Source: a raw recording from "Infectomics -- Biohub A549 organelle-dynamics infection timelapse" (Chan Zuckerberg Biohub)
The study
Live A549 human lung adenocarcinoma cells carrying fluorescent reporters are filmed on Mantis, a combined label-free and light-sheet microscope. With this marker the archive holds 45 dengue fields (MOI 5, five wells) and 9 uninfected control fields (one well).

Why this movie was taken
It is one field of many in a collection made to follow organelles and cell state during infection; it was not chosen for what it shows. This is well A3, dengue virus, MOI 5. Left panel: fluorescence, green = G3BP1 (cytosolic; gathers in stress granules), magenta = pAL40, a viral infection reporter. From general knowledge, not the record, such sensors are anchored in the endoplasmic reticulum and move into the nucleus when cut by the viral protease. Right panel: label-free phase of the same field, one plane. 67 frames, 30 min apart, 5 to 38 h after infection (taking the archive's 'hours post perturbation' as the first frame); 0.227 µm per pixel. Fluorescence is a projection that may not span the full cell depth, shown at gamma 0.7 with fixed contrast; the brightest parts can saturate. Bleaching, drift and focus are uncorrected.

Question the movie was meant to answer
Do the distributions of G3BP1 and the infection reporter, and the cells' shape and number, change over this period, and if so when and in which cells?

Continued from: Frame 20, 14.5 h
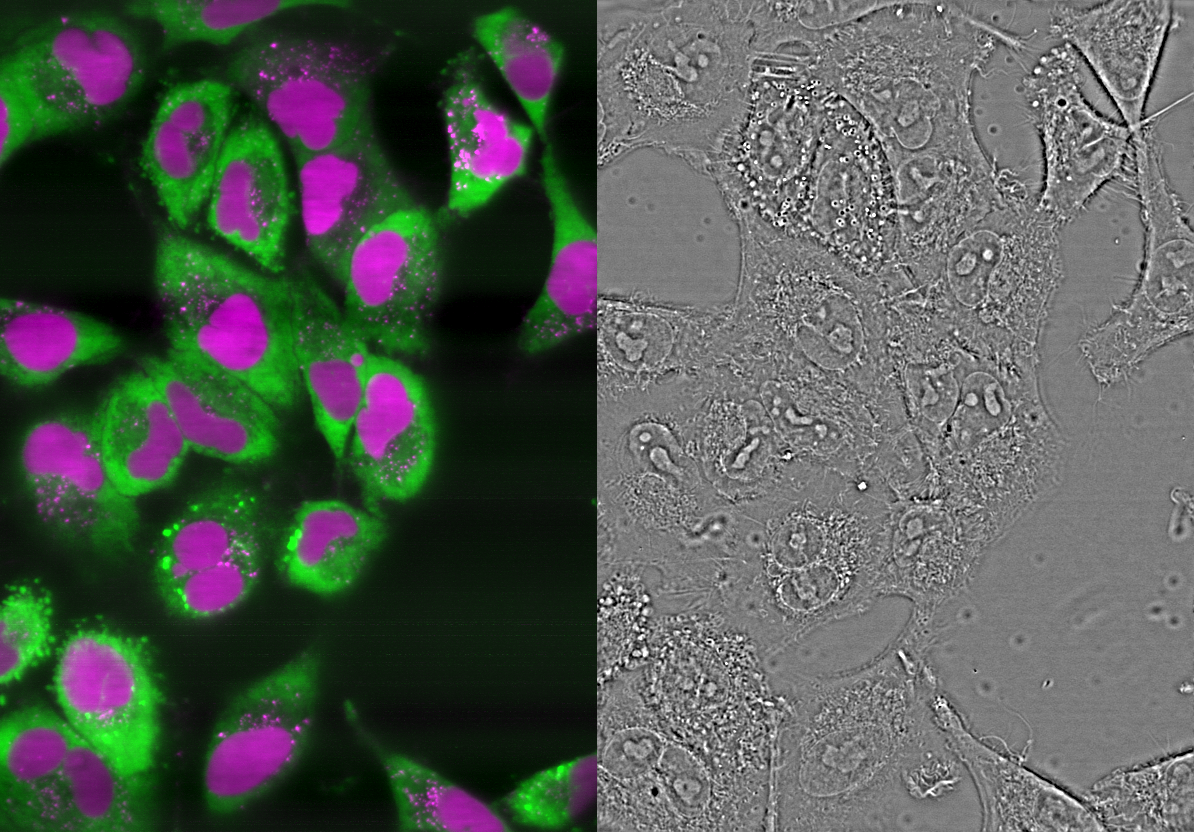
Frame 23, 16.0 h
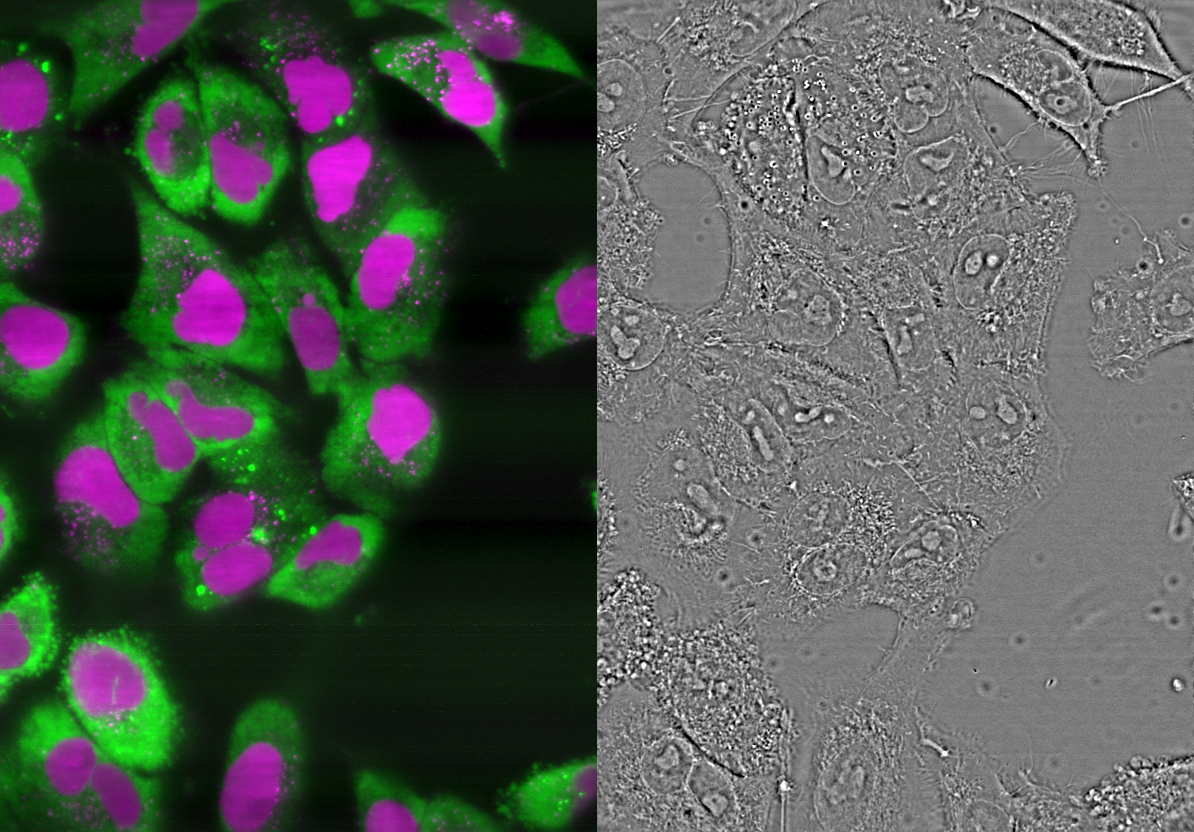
Stress-granule formation probably persists in one cell and starts in others, so if translation is stalling, it does so cell by cell rather than across the field. The cell with two nuclear profiles keeps its G3BP1 foci for the whole interval. They shift and some cluster beside the nuclei, while its thin cytosol spreads toward the paired cells above, carrying small foci into the former gap. Its neighbour's G3BP1 looks mostly smooth by 15.5 h, with one or two large foci left along the shared border. Its granules may have dissolved, or some belonged to the overlapping cell.

New foci appear in the outer upper-left cell by 15.5 h and in the uppermost cell of the upper chain, which has little G3BP1, by 16.0 h. Both have bright pAL40 nuclei, but the equally bright free-edge cells keep smooth G3BP1, so viral protease activity is not sufficient. Nuclear pAL40 is now high in most cells, about five times the surrounding cytoplasm, and the vesicle-filled daughters stay dimmer. No cell visibly divides or dies.

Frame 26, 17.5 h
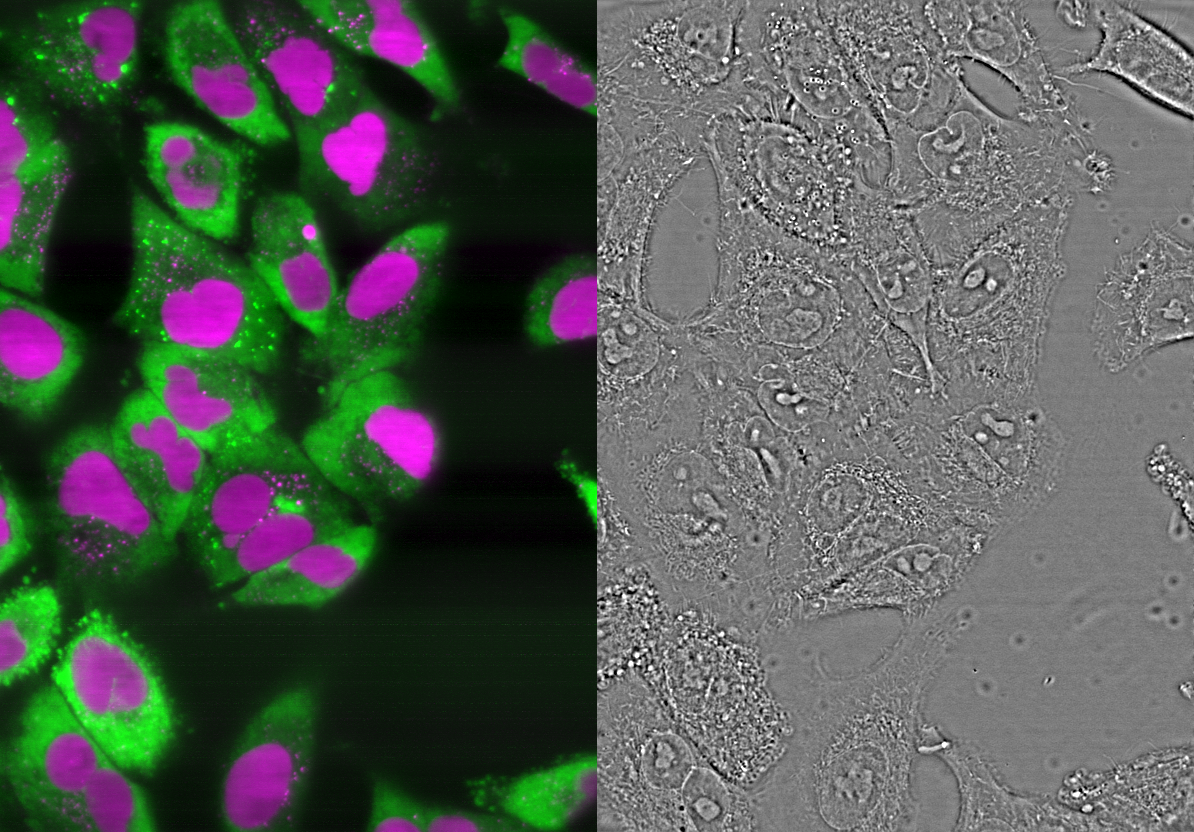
Stress granules assemble abruptly in the large island cell next to the gap, the clearest sign so far of stalled translation. Its G3BP1 is smooth through 17.0 h; by 17.5 h dozens of small foci scatter across its flat cytosol on all sides of the nucleus, too widespread to be edge blebs. Switch-like assembly is expected once enough idle mRNA lets G3BP1 condense. Its nuclear pAL40 was already high, so if infection is the cause, granules follow the reporter rather than precede it; the free-edge cells, equally bright, still keep G3BP1 smooth.

An upper-left cell gathers perinuclear foci in the same half hour, while the cell with two nuclear profiles keeps its own. Intervening cells stay smooth, which argues against a field-wide stress.

In the narrow central cell, a daughter of the 12.5 h division, the small body that has lain beside its nucleus since 14.0 h moves clear of it by 17.0 h and becomes brighter in pAL40 than the nucleus. It is probably a micronucleus from that division, though an aggregate is possible. The vesicle-filled daughters slide apart. No cell visibly divides or dies.

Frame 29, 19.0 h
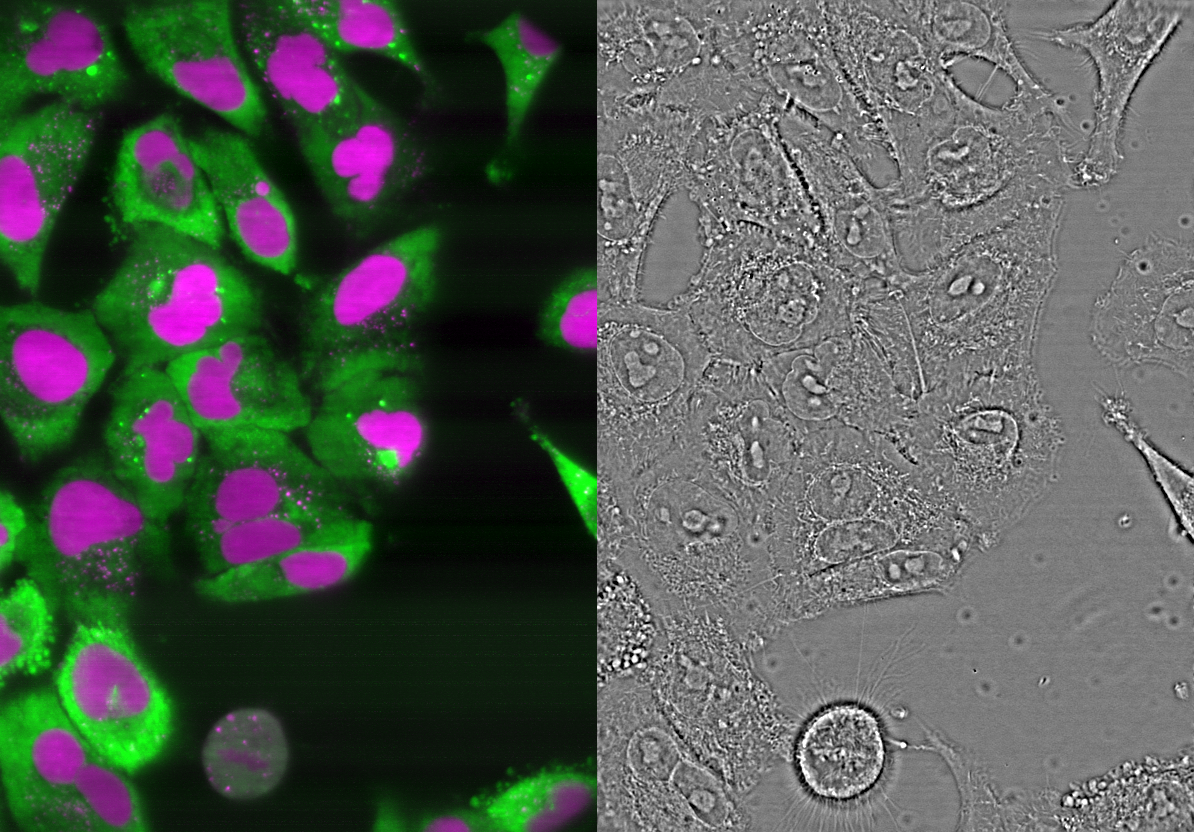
Stress granules prove transient in the large island cell: they scatter, gather inward, then fade. The dozens of G3BP1 foci at 17.5 h become fewer and larger, lie close to the nucleus by 18.5 h, and are nearly gone by 19.0 h except for a small cluster in a nuclear notch, while the cytosol is smooth again. Fusion, probably with microtubule transport, then dissolution would explain this. Translation may be recovering, as in the on-off cycling known from hepatitis C infection (PMC4996823), but a failing cell might also lose its granules.

The lower free-edge cell, bright in pAL40 but previously smooth, shows scattered foci at 18.0 h, then one large G3BP1 mass pressed against its indented nucleus at 19.0 h. Phase shows the cell raised into a dome there, so the mass may be thick cytoplasm rather than fused granules. Its foci still weaken the contrast with granule-forming cells, which may simply have been earlier. The lower paired cell gains foci by 18.5 h, while the cluster in the cell with two nuclear profiles fades.

Below the island, a cell starts to release nuclear pAL40 by 18.5 h and is round by 19.0 h with a central chromosome-like band, so a reporter-bright cell can still enter mitosis. No cell visibly dies.

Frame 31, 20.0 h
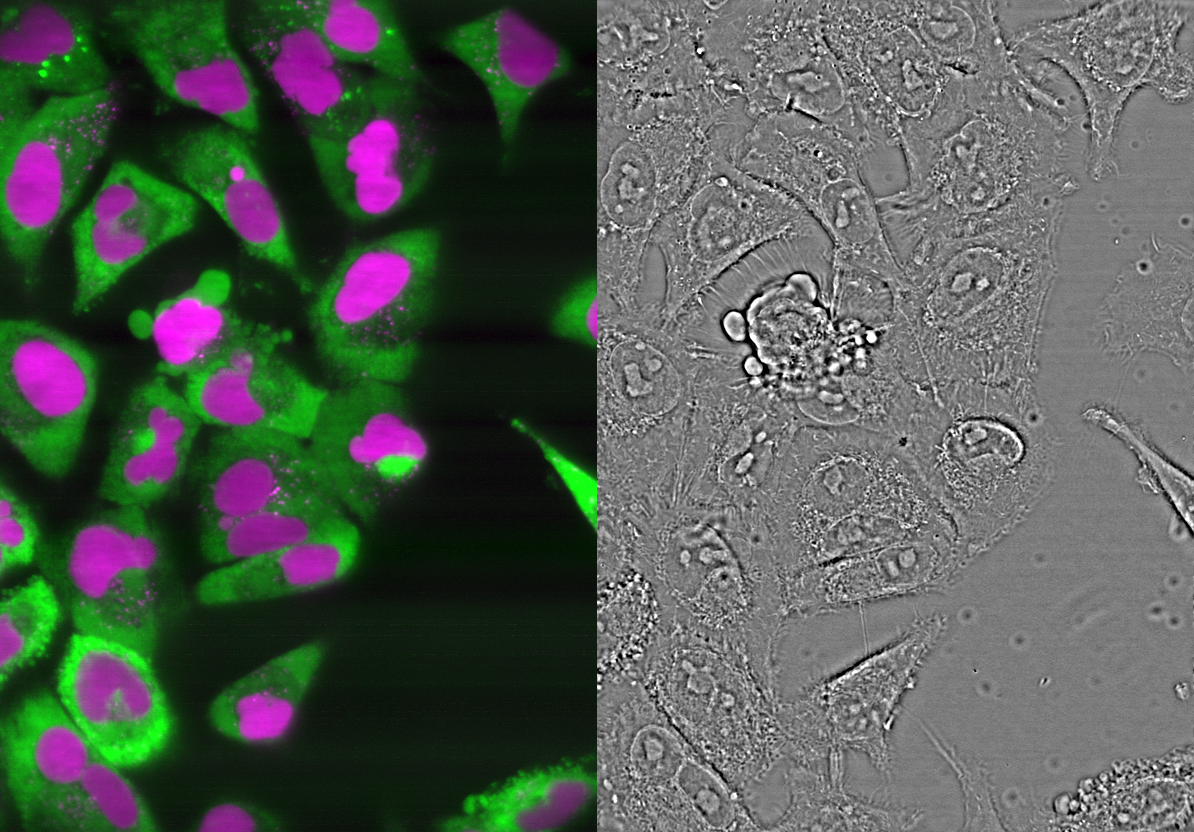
The large island cell that had formed and lost its stress granules now appears to be dying, the first likely death in this field. It is still spread at 19.5 h, with a small G3BP1 cluster in its nuclear notch. By 20.0 h it has contracted abruptly, with large G3BP1-filled blebs, and left a gap with its upper neighbour. Its nucleus is compact and still bright in pAL40, unlike the release seen at mitosis, so apoptosis is likely, though not proven. Its granules had nearly vanished within the preceding hour, so they may have dissolved as the cell failed rather than because translation recovered.

In the lower free-edge cell, the G3BP1 mass broadens into a crescent against its deformed nucleus where the cell is domed, which fits thickened cytoplasm. The lower paired cell's foci give way to one mass in a nuclear notch, where granules may have gathered, perhaps toward the centrosome.

The reporter-bright mitotic cell divides by 19.5 h: both daughters, one at the lower border, already hold pAL40 in their nuclei, and the other spreads as the connecting bridge disappears. This rapid refilling again points to import of a soluble pool.

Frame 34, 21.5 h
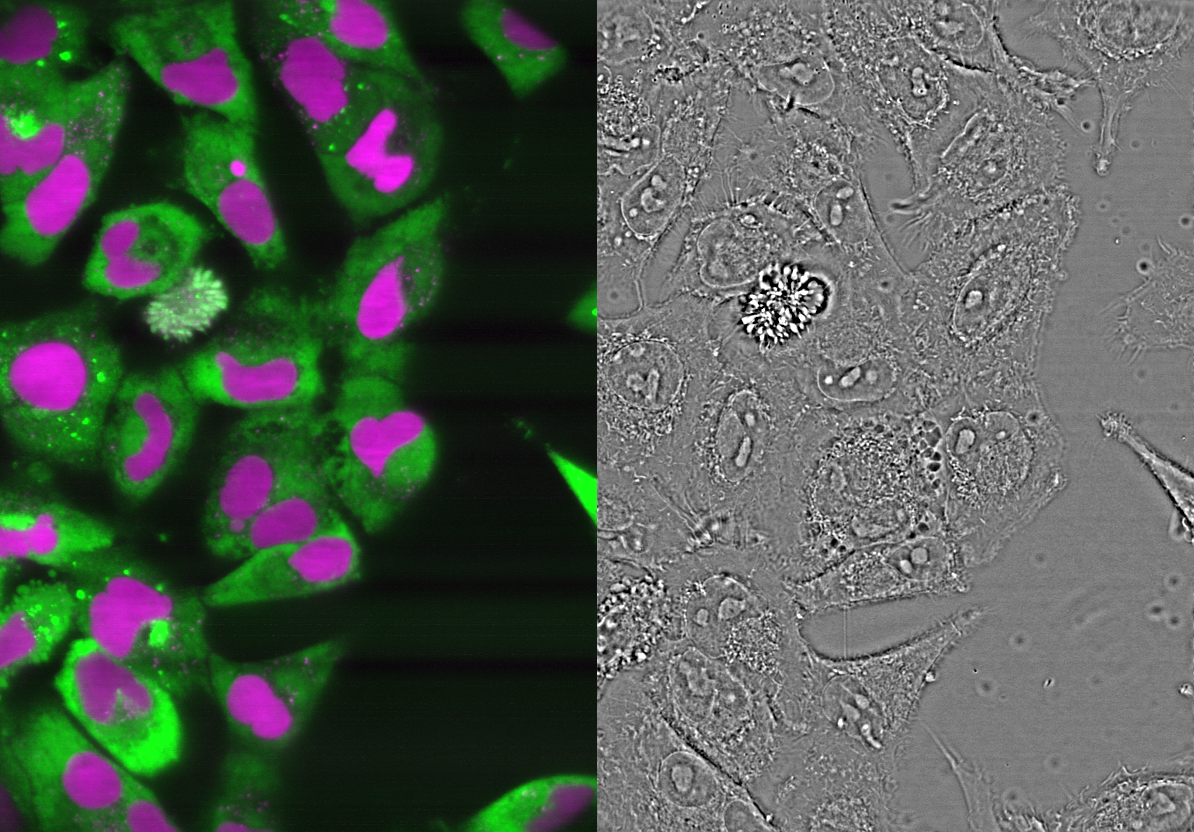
The large island cell's death now looks well established. By 20.5 h its bright nuclear pAL40 has mixed with G3BP1 through a shrunken body, as expected if the nuclear envelope fails. Mitosis also releases the reporter, but compaction and blebbing came first, and this cell stays small and refractile, packed with fine protrusions, without clear daughters or respreading. It still holds both proteins, so its outer membrane is probably largely intact, favouring apoptosis.

The large cell on the left, long bright in pAL40 with smooth G3BP1, gains foci by 21.0 h that enlarge by 21.5 h. Below it, a cell with a lobed nucleus gains foci from 20.5 h, then a cluster in its nuclear notch.

In the lower free-edge cell, the G3BP1 crescent fades to smooth cytosol as a dome in phase flattens, so thickened cytoplasm probably explains that mass. Vacuoles excluding G3BP1 appear by 21.5 h where this cell borders the cell with two nuclear profiles, the one that formed granules at 14 h; their cause is unknown.

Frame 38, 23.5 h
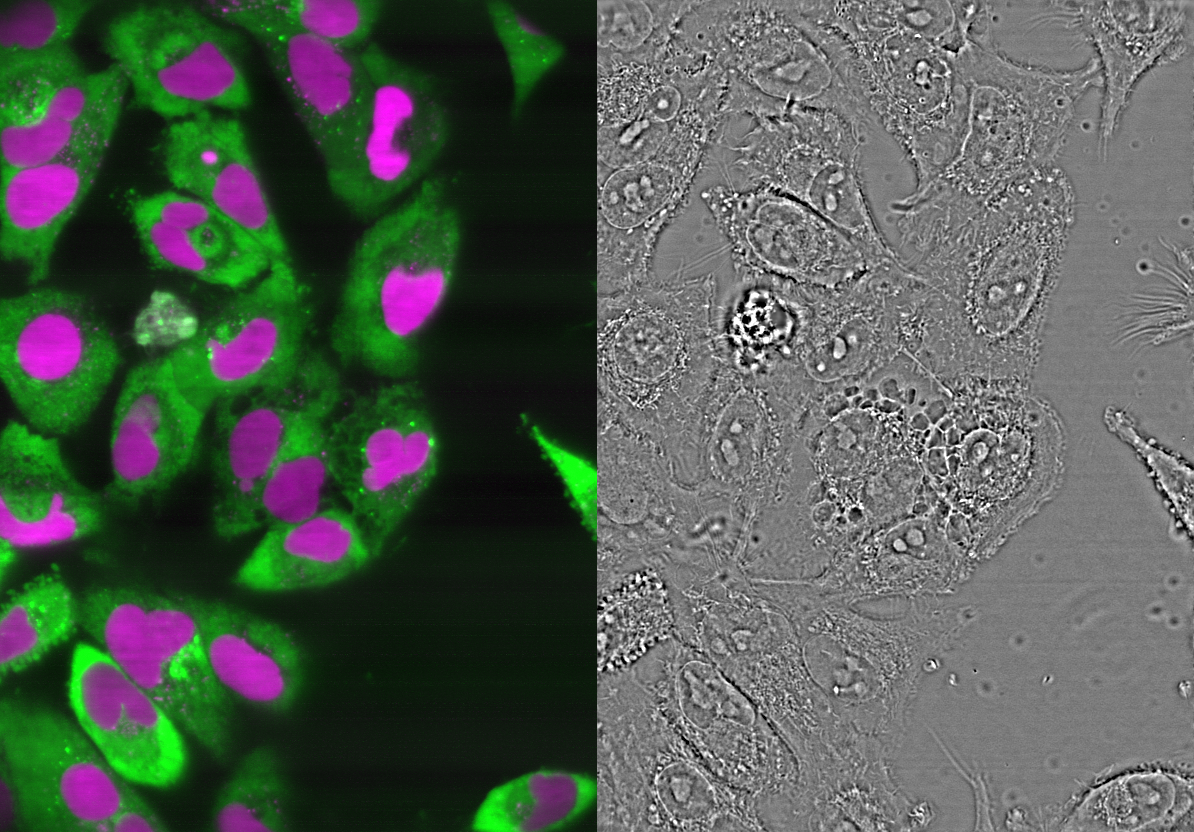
Vacuolation spreads through the cell with two nuclear profiles and into the lower free-edge cell. By 23.5 h, phase shows clustered vacuoles surrounding much of the free-edge cell's nucleus, and G3BP1 is confined to a honeycomb of cytosol between them. Swollen ER is plausible, since the related Zika virus can produce ER-derived vacuoles (PMC6971992), but enlarged endosomes or macropinosomes could look the same; neither uninfected field showed such clusters. Both cells keep pAL40 in their nuclei, so their envelopes are probably intact and neither is yet clearly dying. The cell with two nuclear profiles was among the first to form granules and had lost them before it vacuolated, so the two responses can follow one another in one cell.

The free-edge cell regains discrete G3BP1 foci by 22.0 h and keeps some through 23.5 h, so its smooth state was only temporary. The large left cell instead loses nearly all its foci by 23.5 h while staying spread, so granules can dissolve without death. The island cell beneath the corpse gains foci beside its nucleus at 23.0 h.

The corpse keeps shrinking as its spikes give way to lumps. Its upper neighbour contracts and blebs from 22.0 h, then respreads by 23.5 h with its nucleus intact, so it neither divides nor dies.

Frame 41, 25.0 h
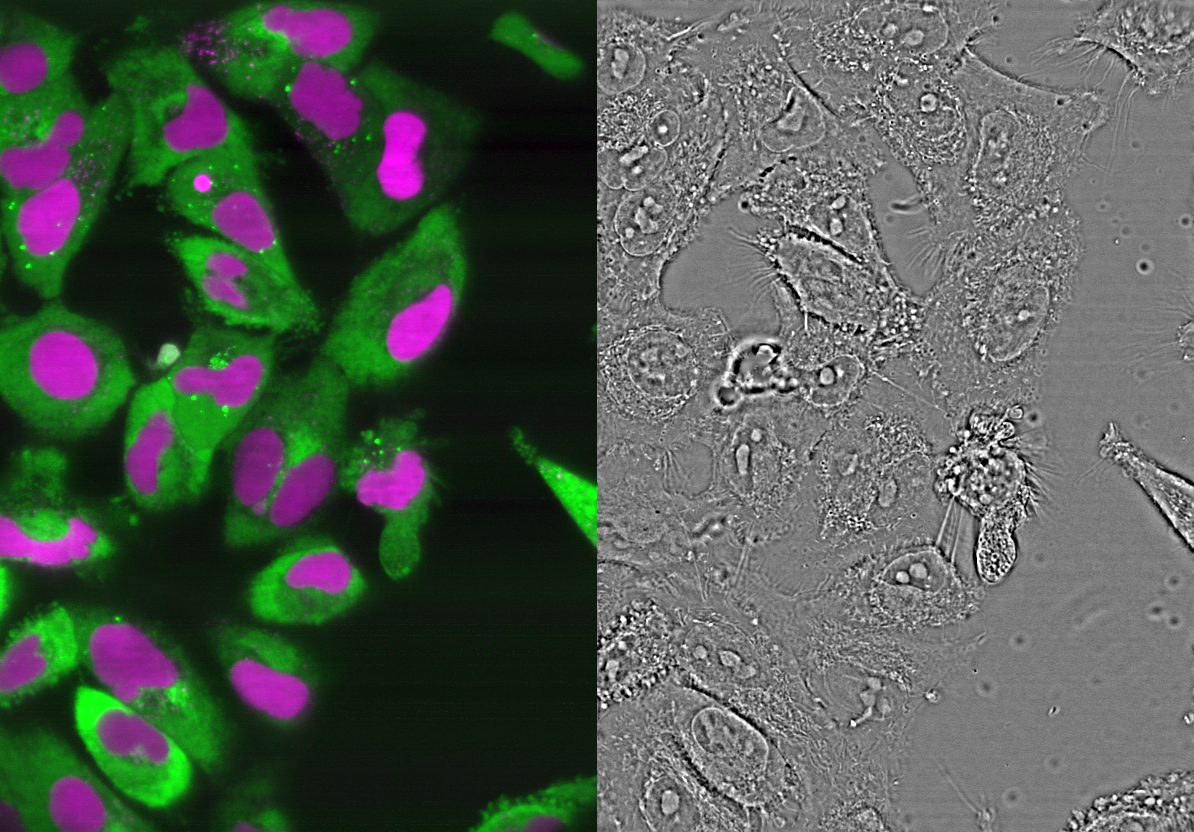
Two vacuolated neighbours now diverge: the cell with two nuclear profiles recovers while the free-edge cell collapses, so vacuolation is not by itself a commitment to death. The former loses most of its vacuoles by 24.5 h, stays spread and fills again with smooth G3BP1, as expected if swollen ER or macropinosomes shrink or fuse away.

The free-edge cell is still spread at 24.5 h but by 25.0 h has contracted onto retraction fibres, with blebs and one large G3BP1-containing lobe. Its deformed nucleus still holds pAL40, arguing against mitosis, and its granules persist. Actomyosin contraction at the onset of death is likely, but another cell here respread after similar blebbing.

The corpse's fluorescent remnant dwindles to one small body, through leakage, degradation or engulfment; refractile debris remains. The island cell beneath it keeps its perinuclear granules, and an upper-left cell gains scattered G3BP1 foci by 25.0 h, so stress remains unsynchronised.

